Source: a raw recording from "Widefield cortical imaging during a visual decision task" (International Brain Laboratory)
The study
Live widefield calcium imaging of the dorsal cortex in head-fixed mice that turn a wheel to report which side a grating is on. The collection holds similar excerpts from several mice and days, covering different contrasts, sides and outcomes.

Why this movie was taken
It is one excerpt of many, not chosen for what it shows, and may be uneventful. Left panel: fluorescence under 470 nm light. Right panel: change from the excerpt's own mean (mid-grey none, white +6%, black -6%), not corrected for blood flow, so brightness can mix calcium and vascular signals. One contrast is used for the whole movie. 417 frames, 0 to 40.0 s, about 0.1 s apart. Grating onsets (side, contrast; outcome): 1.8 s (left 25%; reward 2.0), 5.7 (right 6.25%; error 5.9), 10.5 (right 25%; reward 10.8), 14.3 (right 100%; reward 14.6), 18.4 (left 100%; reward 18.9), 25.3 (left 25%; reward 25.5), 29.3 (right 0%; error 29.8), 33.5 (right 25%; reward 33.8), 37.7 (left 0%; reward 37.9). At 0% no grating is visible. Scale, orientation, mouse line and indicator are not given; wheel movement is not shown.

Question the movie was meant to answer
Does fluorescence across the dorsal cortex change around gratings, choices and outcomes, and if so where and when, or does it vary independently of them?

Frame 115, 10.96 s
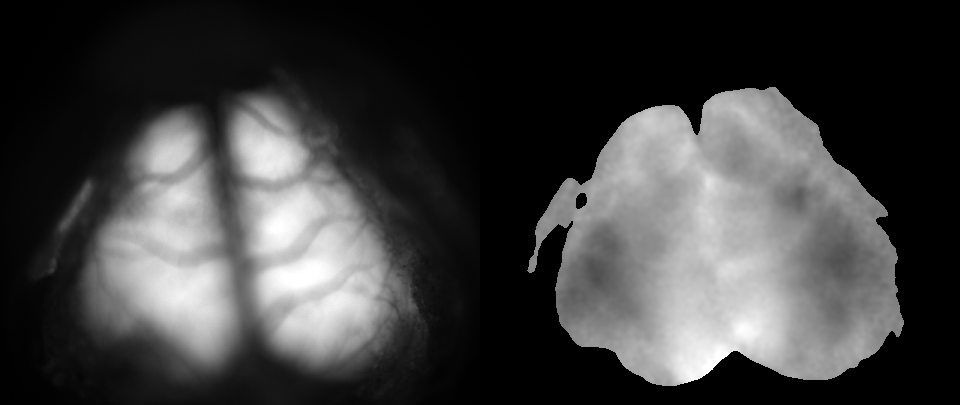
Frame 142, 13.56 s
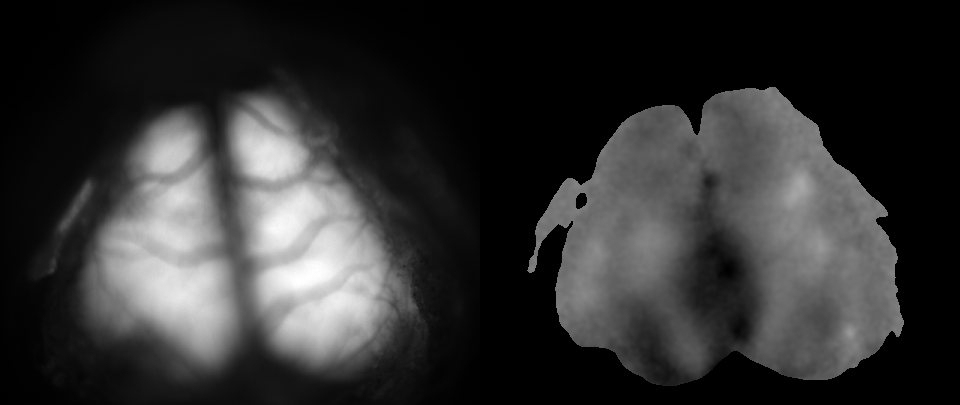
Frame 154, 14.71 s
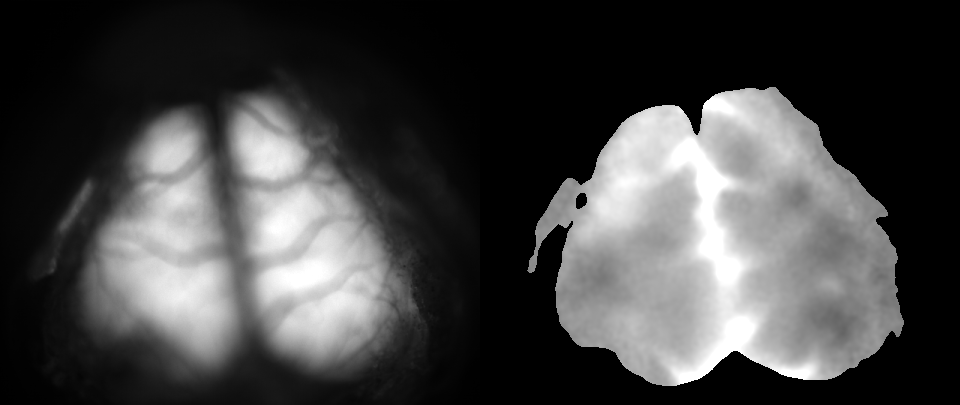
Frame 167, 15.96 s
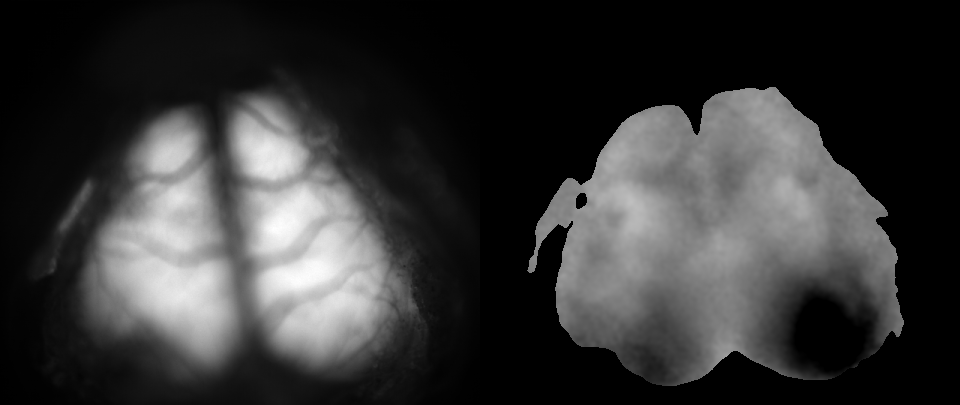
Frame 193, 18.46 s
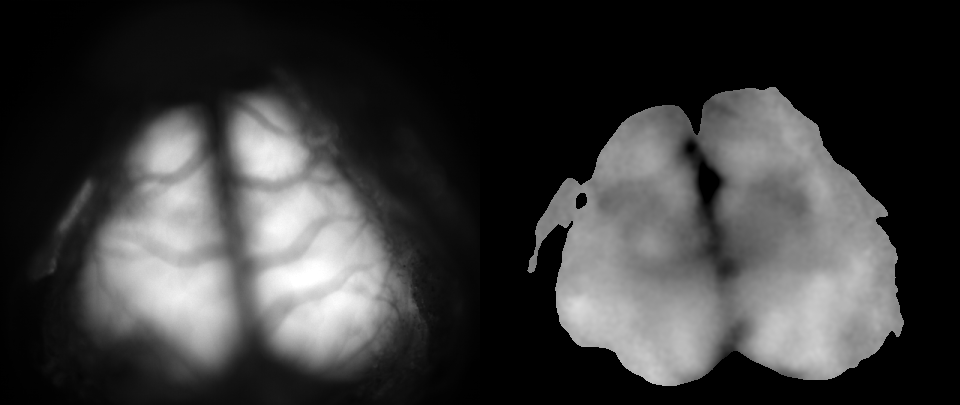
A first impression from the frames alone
One sensorimotor patch brightens while its mirror patch is dark after right trials, with a reversed bias after the last left trial. Frames: after the right gratings at 10.5, 14.3 and 33.5 s, the patch in the less-exposed hemisphere is bright (11.35, 14.71-14.81, 33.85-34.33 s). A small focus near the mirror position in the other hemisphere is dark at 10.96, 14.71 and 33.85 s. That focus had been bright before two of these trials (13.56-13.65 and 31.92 s). After the left trial at 37.7 s the better-exposed patch is the stronger one (38.85-39.33 s). The notes treat these as separate bursts or as independent of side. Inference: a turn- or paw-specific contralateral sensorimotor signal may sit under the widespread rise. Exceptions weaken it: the less-exposed frontal-lateral cortex also brightened in the left trial near 18.65 s, and both patches rise at 23.94 s with no trial.

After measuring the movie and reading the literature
One-sided frontal-lateral brightening follows rightward choices
In one mouse, 5 of 7 "right" reports but 0 of 22 "left" reports made a patch of image-left frontal-lateral cortex outshine its mirror patch strongly around the outcome; left reports, including wrong ones to a right grating, gave nearly equal patches and not the mirror image.

Not testable here: first wheel movement, which paw moved, atlas position and blood correction. What follows is therefore about reported side, and the motor cause is inference.

When this mouse reported right, image-left frontal-lateral cortex outshone its mirror. Across three days' movies the difference exceeded 2.8% in 5 of 7 right reports and 0 of 22 left reports. The reader's three trials are real: 2.9, 3.0 and 5.2%. The mirror focus is darker than its surroundings in the named frames, though below the excerpt mean in only two of three. The claimed reversal fails as a rule: just 5 of 22 left reports lean the other way, and the last one does so only a second after reward.

Errors separate grating from report. Five right gratings answered left gave 0.44%, like rewarded left reports (0.64%) and unlike right reports (2.99%). Among right gratings alone the difference remains, p 0.033, and before onset there is none, p 0.68. Within-movie permutation over the two informative days gives p 0.003.

Several results go against a strong reading. The held-out day alone is weak (p 0.12 on means, 0.28 detrended). An automatically placed patch found nothing significant in either movie. The effect is not clearly present before the outcome (p 0.09), and it is not a pair of local patches: 38 of 45 positions over the hemisphere share its sign, though middle-posterior cortex does not. One right trial lacks it and one left trial has it. Three movies of two other mice show no significant difference but have too few opposite choices. Large lateral fluctuations also occur outside trials on 05-24.

Preparation of the movie did not create it. The raw panel reproduces the difference (r above 0.99) at the same strength, so display scaling and excerpt mean are excluded; image motion is about 0.1 px at most and its removal leaves the effect. Averaging over the outcome hides exact onset, and an excerpt offers few right trials. A vascular share remains possible.

The likeliest account is a turn-execution and feedback signal specific to one report in this animal, perhaps an asymmetric paw strategy. The simple 'contralateral turn' rule is only half met, since left reports give no mirror image. The brain-wide map paper notes one- and two-paw wheel use and warns against simple lateral expectations (PMC12408349). The nearest result is post-movement action selectivity in neurons, peaking 200-300 ms after movement, with no widefield left/right difference beforehand (PMC8324299). What remains new is its visibility, one-sided, in single widefield trials of one mouse.

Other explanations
Exclusive of the explanation above (60%): 
1. Spontaneous lateralised fluctuation or chance with few trials, about 17%: excursions to +4.5/-5.0 occur outside trials on 05-24; against, permutation, circular-shift and pre-onset control. 
2. Blood flow as main source, about 8%: effect is broad; but rise is fast and not vessel-shaped; no 405 nm data. 
3. Grating side or contrast, about 6%: five right-grating errors behave like left reports, right-gratings-only p 0.033; errors are all at 0-12.5% contrast. 
4. Block, time or reward/lick state, about 6%: detrended p 0.011, second half p 0.013, rewarded-only p 0.013; the held-out day alone loses significance when detrended. 
5. Motion, illumination, display or excerpt mean, about 3%: see artefact tests. 
Within the 60%: an asymmetric one-paw or postural strategy is favoured by the one-sidedness but untested.

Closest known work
PMC8324299 (opened), nearest: similar wheel task, widefield GCaMP6; bilateral movement activity; Left vs Right indistinguishable in widefield BEFORE movement; neurons encoding the selected action rare before and substantially more after movement, peaking 200-300 ms after onset (text on Fig. 2o-p). Same: action-side signal around/after movement over a bilateral rise. What is left as new: only that it shows in uncorrected widefield single trials, and one-sidedly, in one mouse; here aligned to outcome, not movement. 
PMC12408349 (opened): left/right choice decodable across many regions, weaker in many cortical areas; mice use one or both paws, so no simple relation to laterally specific motor areas should be expected. Neuropixels. 
PMC9991922 (opened): widefield in an auditory licking task; raw activity largely symmetric, contralateral choice kernels in M2. 
PMC12408363 (opened): same task and modality, prior decoding. 
PMC9671502, PMC8387156, PMC13104950: seen in searches, not opened.

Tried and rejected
Automatic patch (peak of choice-balanced bilateral response): main movie fell on a frontal site, p 0.26; 05-26 near the patch, p 0.17. Strict geometric mirror of the left patch weakens it (p 0.026-0.029 on means). Patch-specificity rejected: 38 of 45 grid positions share the sign. Pre-outcome lead not established (p 0.09). Subsets in the main movie alone are underpowered (p 0.10 right gratings only; p 0.17 contrast-matched). Windows -1.5 to -0.5 s before onset lean the other way (p 0.98 one-sided): d tends to be lower before right trials, perhaps regression or prior state. Late reversal after left trials inconsistent. First phase-correlation motion estimate was implausibly small and replaced. Many windows and patches were tried without multiplicity correction.

